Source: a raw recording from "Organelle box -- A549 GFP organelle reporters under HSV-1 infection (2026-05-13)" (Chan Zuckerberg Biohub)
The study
Live A549 human lung adenocarcinoma cells, each well carrying one GFP-tagged organelle marker, were filmed uninfected or after adding mCherry-tagged herpes simplex virus 1 (HSV-1) at MOI 3, on a spinning-disk confocal.

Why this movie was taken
It is one of 15 infected fields of well C3; 9 uninfected fields of well D3 carry the same marker. It was not chosen for what it shows and may be uneventful. Top left: GFP-tagged COG8, a Golgi apparatus marker, as a maximum projection that may not span the full cell depth. Top right: label-free phase, reconstructed from brightfield, one plane. Bottom left: the virus's mCherry, which fills infected cells, one plane. Bottom right: Hoechst (DNA), one plane. There are 8 frames, at 0, 3, 6, 9, 12, 15, 18 and 21 h after virus addition; 0.352 µm per pixel. Cells can move, divide or detach unseen between frames. Fluorescence is shown with gamma 0.7 and fixed contrast; the brightest parts can saturate. Bleaching, drift and focus are uncorrected. Fields of one well may overlap and are not independent replicates.

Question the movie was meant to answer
Over 21 h after virus addition, do the COG8 signal, cell shape, viral mCherry and nuclear DNA stain change, and if so when and in which cells?

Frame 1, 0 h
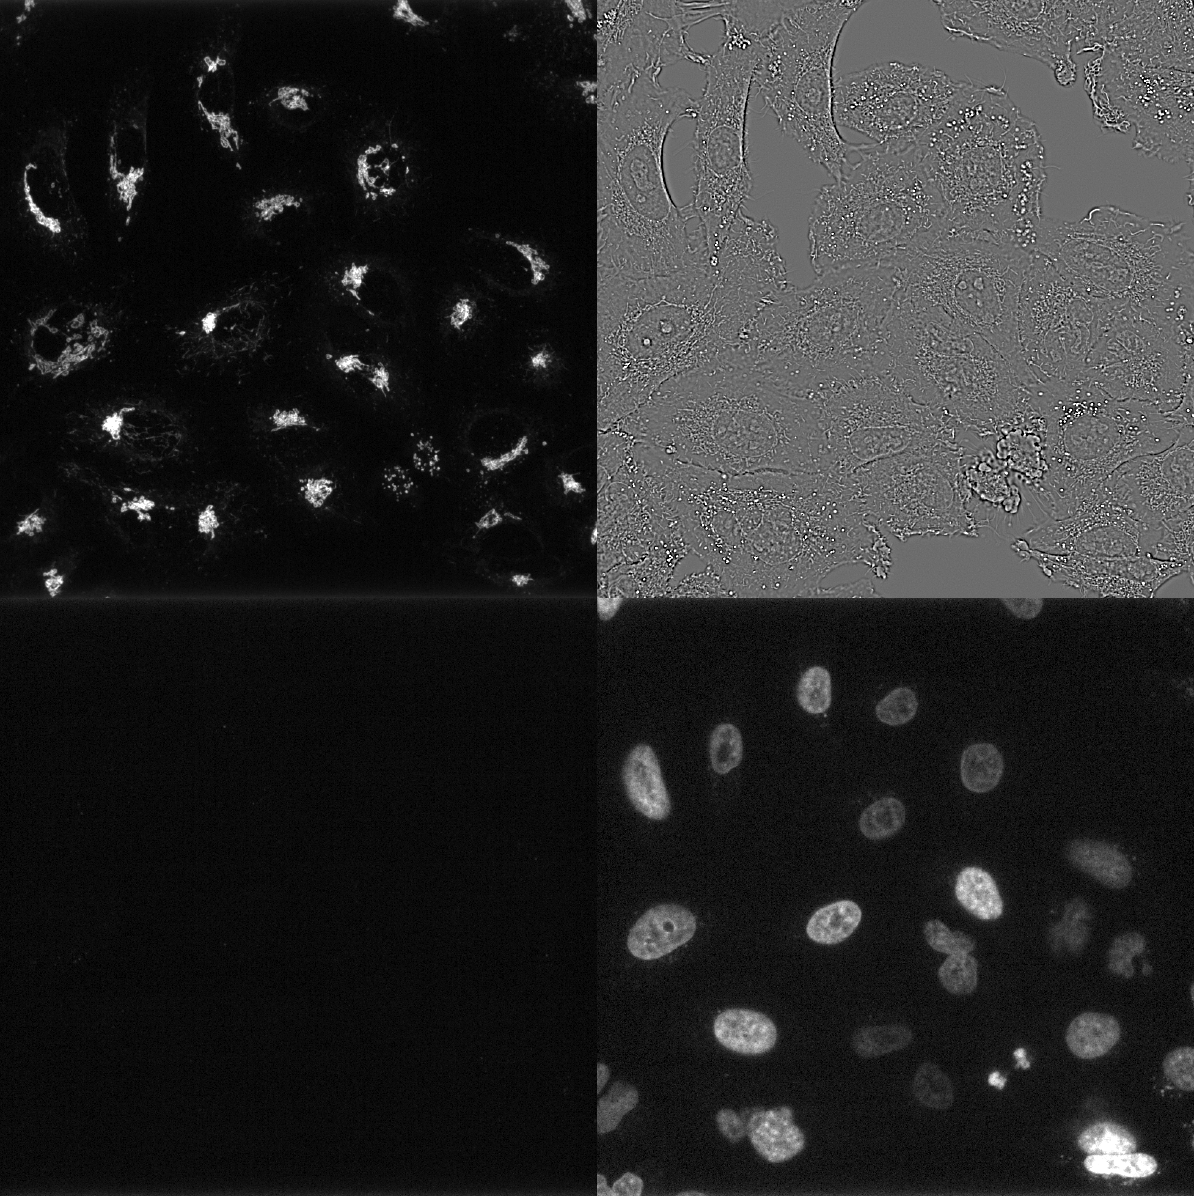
These A549 lung carcinoma cells are at the start of infection, with no sign yet of viral gene expression: the mCherry panel is essentially dark, as expected before incoming genomes have been transcribed and translated. COG8 is a subunit of the conserved oligomeric Golgi complex, which tethers vesicles recycling enzymes between cisternae and so maintains glycosylation. In most cells it marks a compact ribbon hugging one side of the nucleus, the layout microtubules and dynein normally maintain around the centrosome; in a few it spreads partly around the nucleus.

The cells are flat and spread, in a patchy sheet with open gaps. Most nuclei are smooth ovals with visible nucleoli, but several are lobed or accompanied by small DNA bodies, an aberration present before infection could have caused it. One adjoining pair of rounded, blebbing cells holds small, condensed DNA masses and COG8 scattered into dots. They are probably daughters finishing mitosis, when the Golgi is dispersed, though apoptosis is possible.

HSV-1 replicates in the nucleus and, in other work, uses Golgi-derived and endosomal membranes for envelopment and disperses the Golgi late. At MOI 3 about 95% of cells should receive virus if infection is efficient, so the test is whether Golgi, shape and chromatin change as mCherry appears.

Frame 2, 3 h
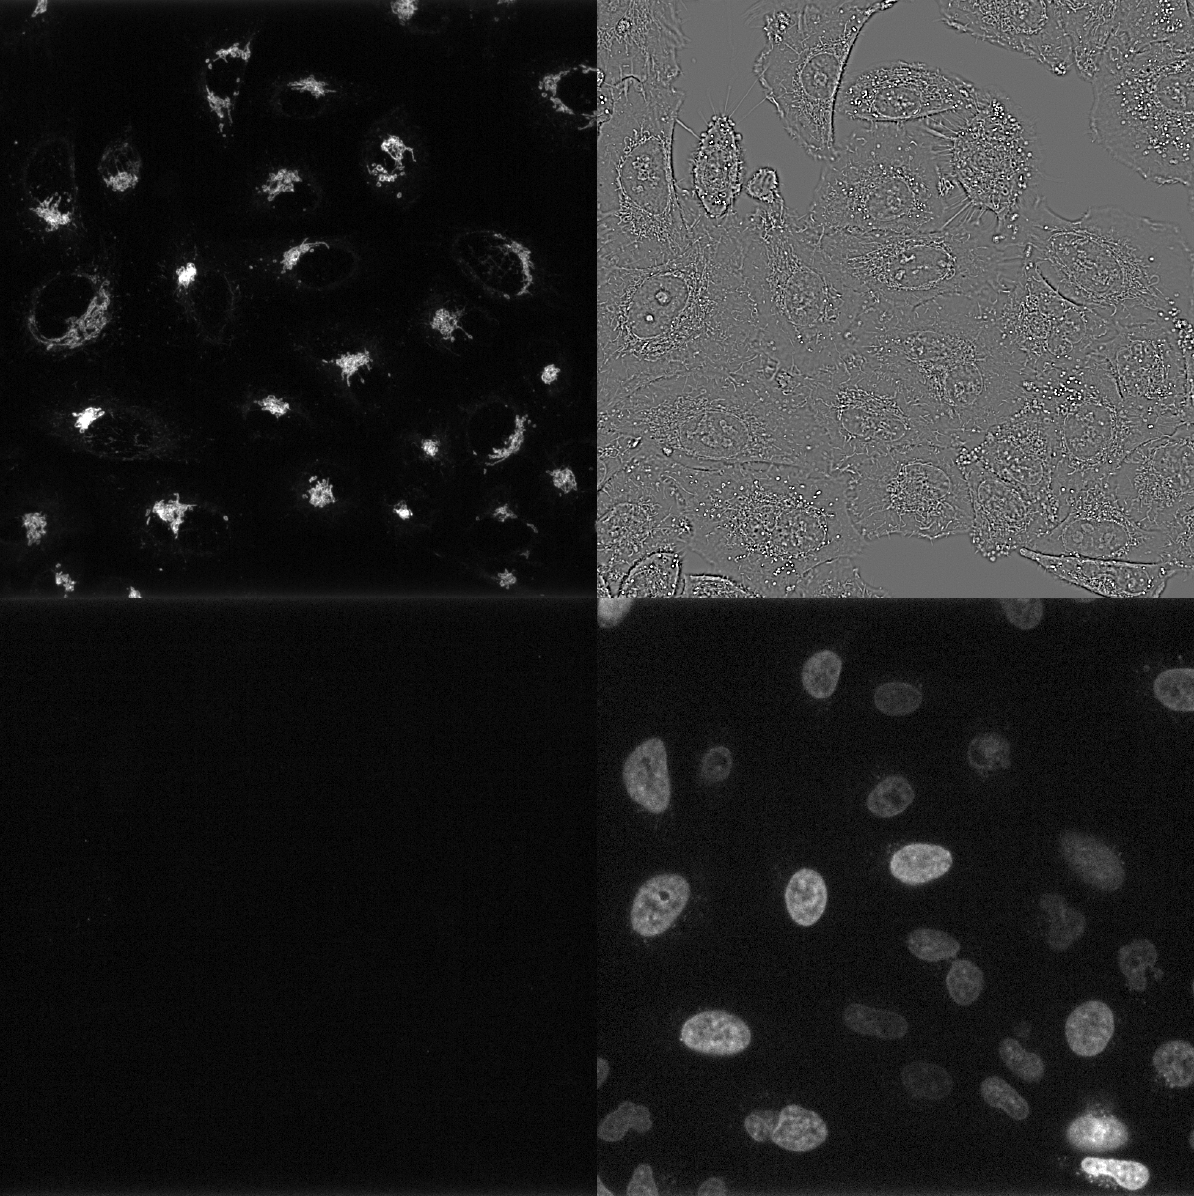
The condensed pair from 0 h has completed mitosis: two flat cells now lie there, each with an interphase nucleus and a small, compact COG8 cluster beside it. This makes apoptosis unlikely and shows that these daughters could still rebuild a Golgi from scattered elements. A small DNA body beside one nucleus may be a micronucleus from a missegregated chromosome.

Viral mCherry remains undetectable in every cell, so no reporter expression is visible yet, although entry and immediate-early transcription could be under way. Most cells keep a juxtanuclear ribbon and smooth nucleus.

Two cells bordering the upper gaps have contracted, leaving thin retraction fibres. Their nuclei are smaller or more irregular and fainter in Hoechst, while their COG8 stays close to the nucleus. HSV-1 makes cells retract in other work, so this may be an early effect, but ordinary edge retraction or stress is possible. Most other nuclei also lose about 30% of their Hoechst signal, against 3–17% in three uninfected fields. The dimming may therefore partly reflect virus addition, though stain loading in another well or focus could contribute, and it does not single out the contracted cells.

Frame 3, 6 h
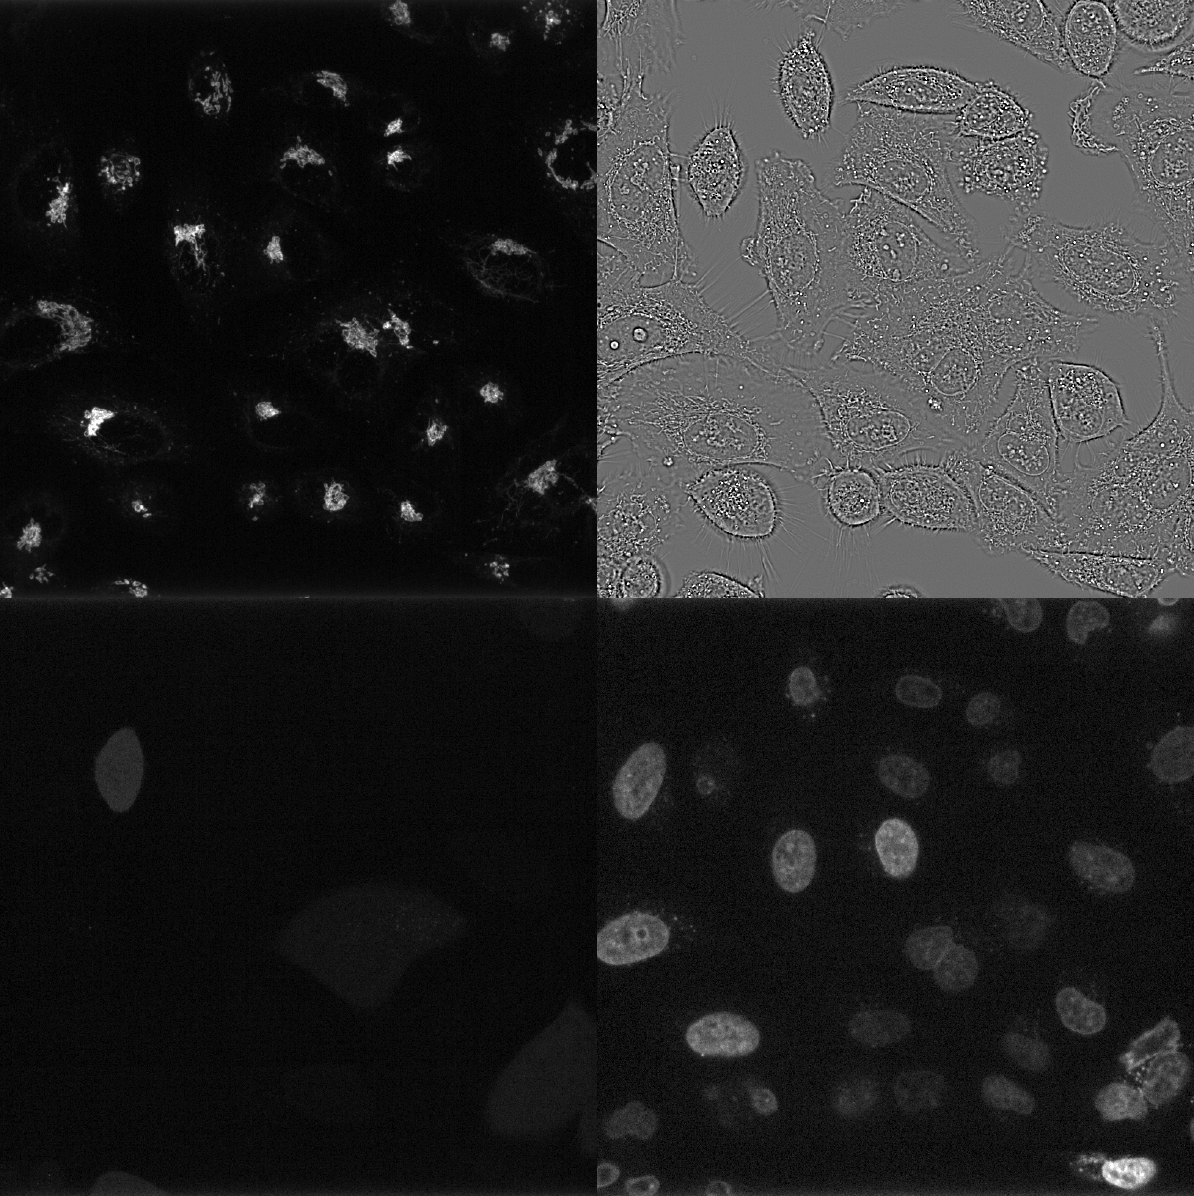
Viral gene expression has become visible in a minority of cells, and cell fusion appears to have begun. The strongest mCherry fills the spindle-shaped cell bordering the upper gap, one of the two that had contracted at 3 h. Its COG8 cluster has broken into scattered dots, and its nucleus is barely stained apart from a small ring-like DNA body. This supports early viral retraction there, although the reporter appears only after the shape change.

At the lower right edge, three nuclei that seem to have had separate cells and COG8 clusters at 3 h now crowd around one shared cluster inside a single mCherry-positive outline, and DNA already lines the rim of at least one. The weakly positive central cell spans three nuclei: an apposed pair that already shared one COG8 cluster at 3 h, and a third from a neighbour with its own. Both are probably young syncytia made by viral glycoproteins. Their COG8 remains largely clustered, so neither reporter expression nor fusion need coincide with dispersal.

The other cell contracted at 3 h has been replaced by two small cells, each with its own nucleus and COG8 cluster; it probably divided, which weakens the viral reading there. Several mCherry-dark cells also retract and round, widening the gaps; they may be infected below detection or stressed.

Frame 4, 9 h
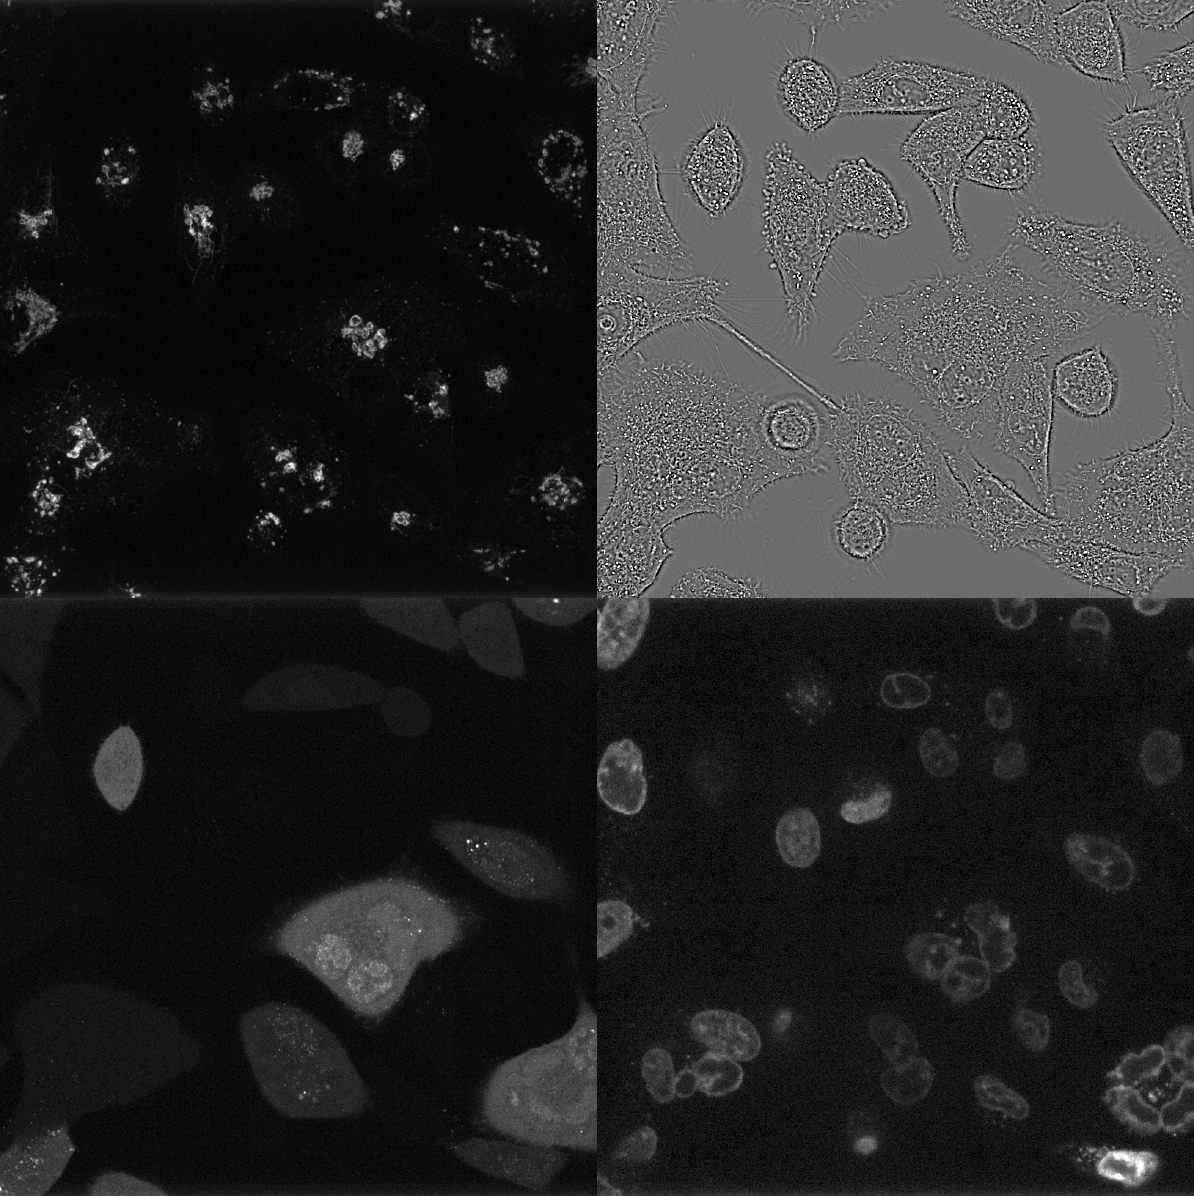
Infection has entered its replicative phase in many cells, and neighbours continue to fuse. mCherry is now visible in roughly 60% of cells. It has risen sharply in the central syncytium, whose three nuclei have drawn together; two of these contain granular mCherry, possibly from a tagged viral protein gathering in replication or assembly sites. In the lower middle, two nuclei from cells that were separate at 6 h, one already weakly positive, now lie in one mCherry-positive outline. Nuclei have also clustered within a broad cell at the lower left, and the lower-right syncytium now holds at least four nuclei in a ring around its COG8. Together this favours syncytium formation by viral glycoproteins.

Hoechst-stained DNA now lines the rim of many nuclei, leaving dim interiors, as when HSV-1 replication compartments push chromatin aside in other work (PMC5378911). COG8 ribbons have broken into rings and dots, including around the nucleus of the newly positive oval cell beside the syncytium. An mCherry-dark cell in the middle keeps its ribbon and smooth nucleus, while its contracted neighbour, also dark, has a shrunken, bean-shaped nucleus, so contraction alone does not report infection.

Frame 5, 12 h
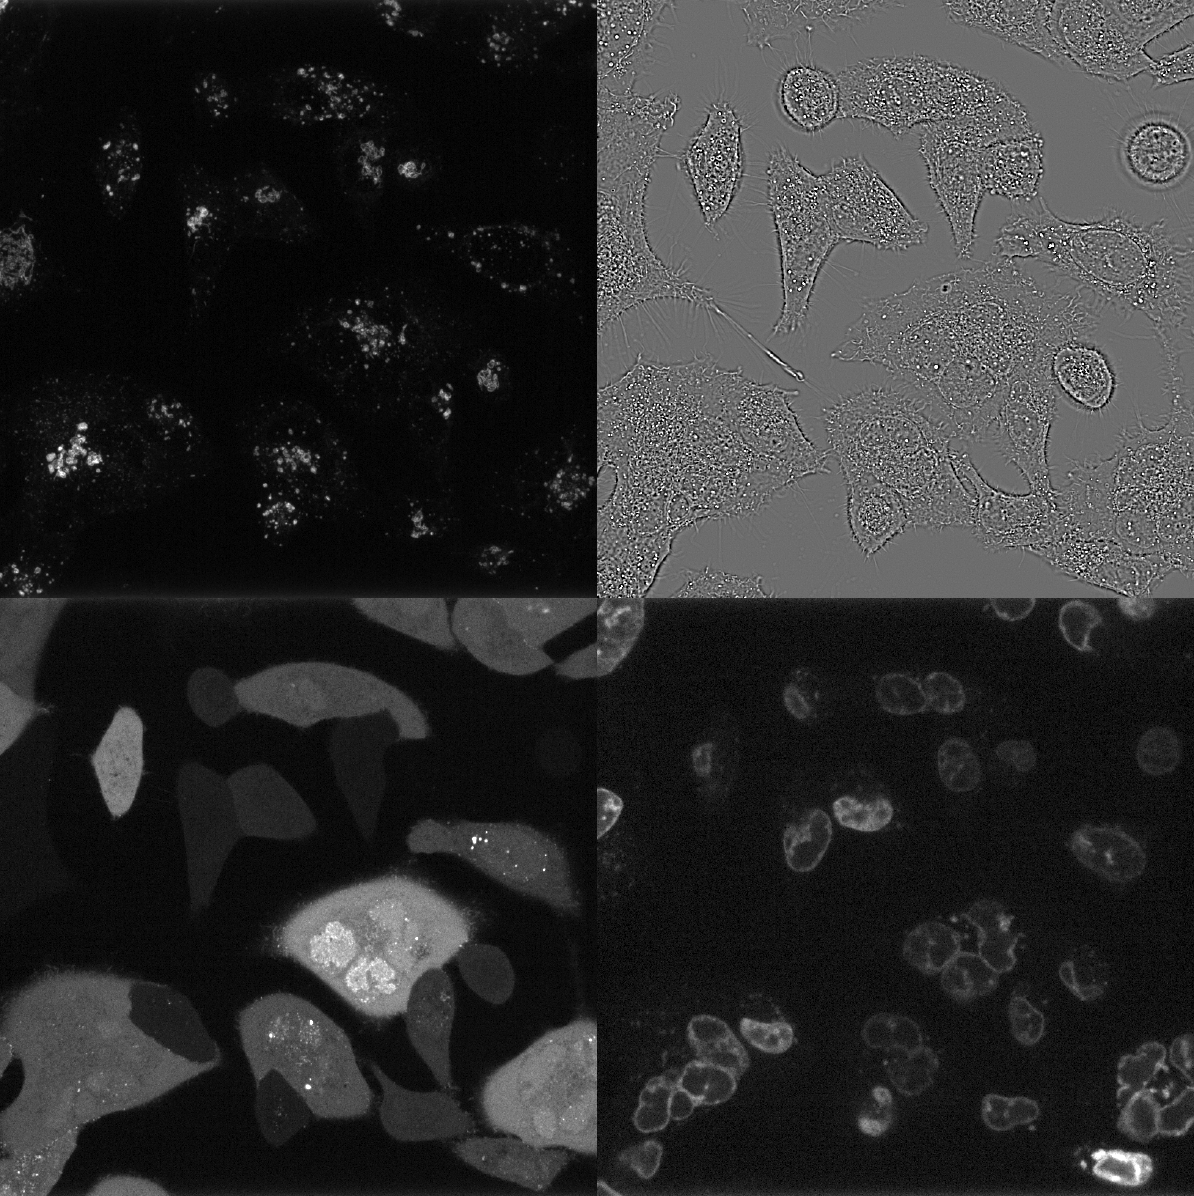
Viral gene expression has now reached nearly every cell, but at very different levels, so infection is asynchronous. The adjacent middle pair, both dark at 9 h, are weakly positive. The one that had kept its ribbon now has smaller, fainter COG8 fragments and chromatin drawn toward the nuclear rim. Its contracted partner has spread again, so its earlier contraction was reversible.

Fusion continues selectively. Along the upper gap, the long cell and its small neighbour now share one mCherry-filled outline with two adjoining nuclei and mingled COG8 dots. At the lower left, a formerly rounded cell has flattened against the syncytium yet stays much dimmer, so their cytoplasms have not mixed.

In the central syncytium, granular mCherry now fills two lobed nuclear territories, probably enlarging replication or assembly compartments, while its COG8 rings have broken into smaller dots. A newly rounded cell at the right edge has little COG8 left, though part may lie outside the projected depth; its uncondensed nucleus argues against mitosis.

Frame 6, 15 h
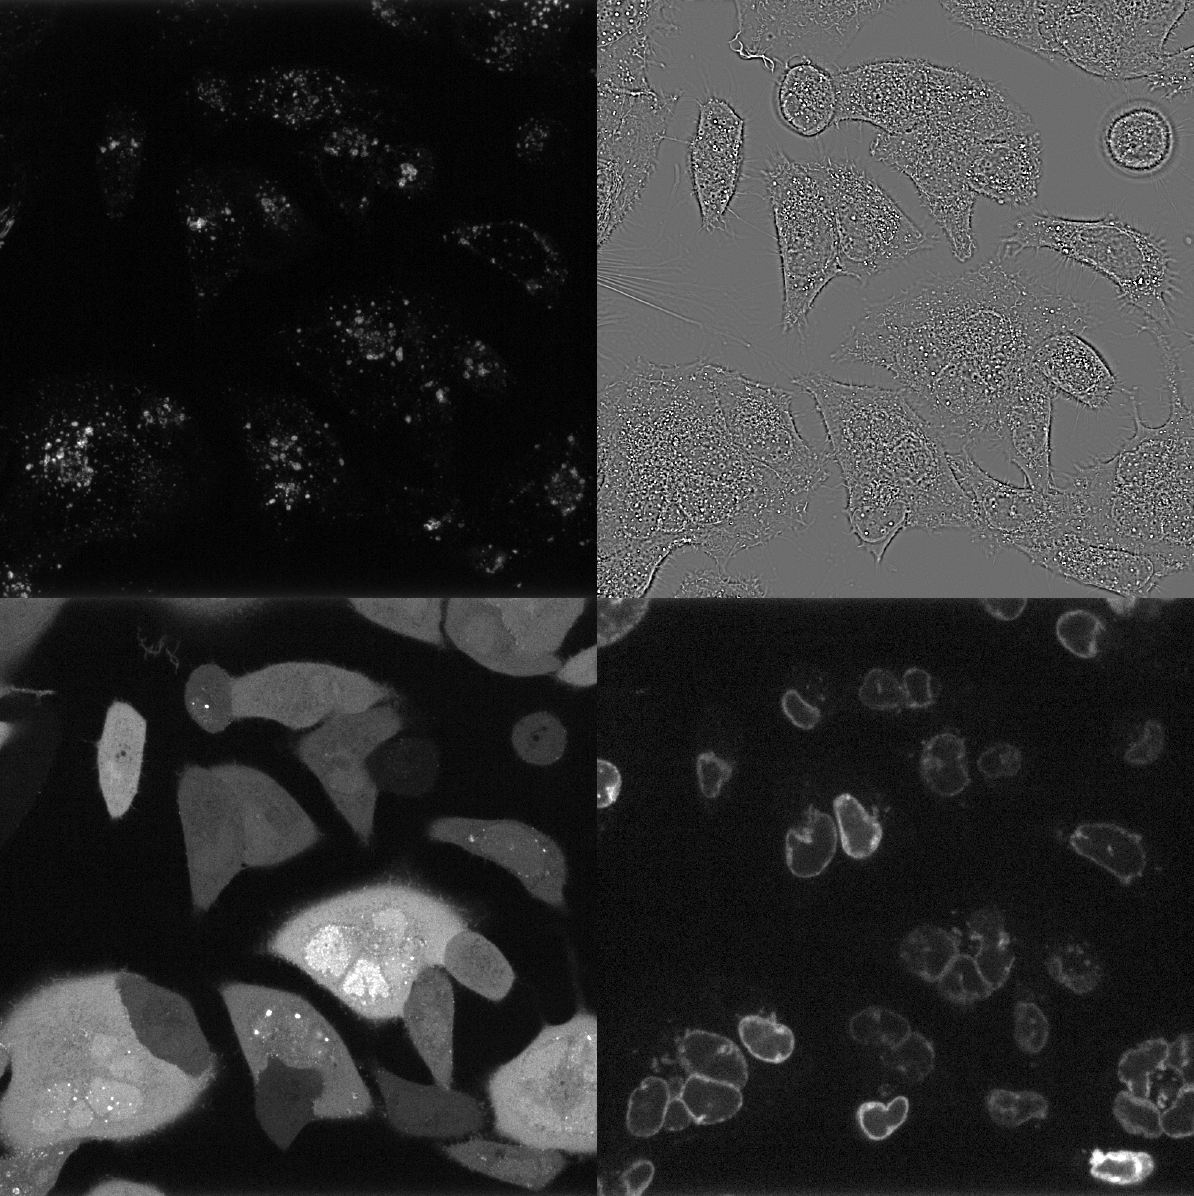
Infection is catching up in the late-starting cells, and COG8 fragmentation follows. The adjacent middle pair have risen to similar moderate mCherry, their COG8 is now scattered into dots, and chromatin lines both nuclei, which have drawn together. The sharp, roughly 1.5-fold mCherry step between them at 12 h has vanished, as expected if their cytoplasm has begun to mix, but parallel expression is possible, since a faint boundary remains. The cell below the upper syncytium also brightens, while its right-hand neighbour stays dim.

At the lower left, the syncytium's nuclei now hold more mCherry than its cytoplasm, within enlarged, hollow-looking chromatin rims. Its clump of large COG8 rings has partly dispersed, leaving some rings among many finer dots. This fits expanding viral replication compartments and continued Golgi disassembly. The dim cell pressed against it keeps a sharp border, so contact alone has not caused fusion, yet its chromatin has also become rimmed.

At the left edge, a cell has withdrawn, leaving long retraction fibres. The rounded cell at the right edge is now weakly mCherry-positive and shows COG8 dots again, so its apparent 12 h loss was probably a depth effect.

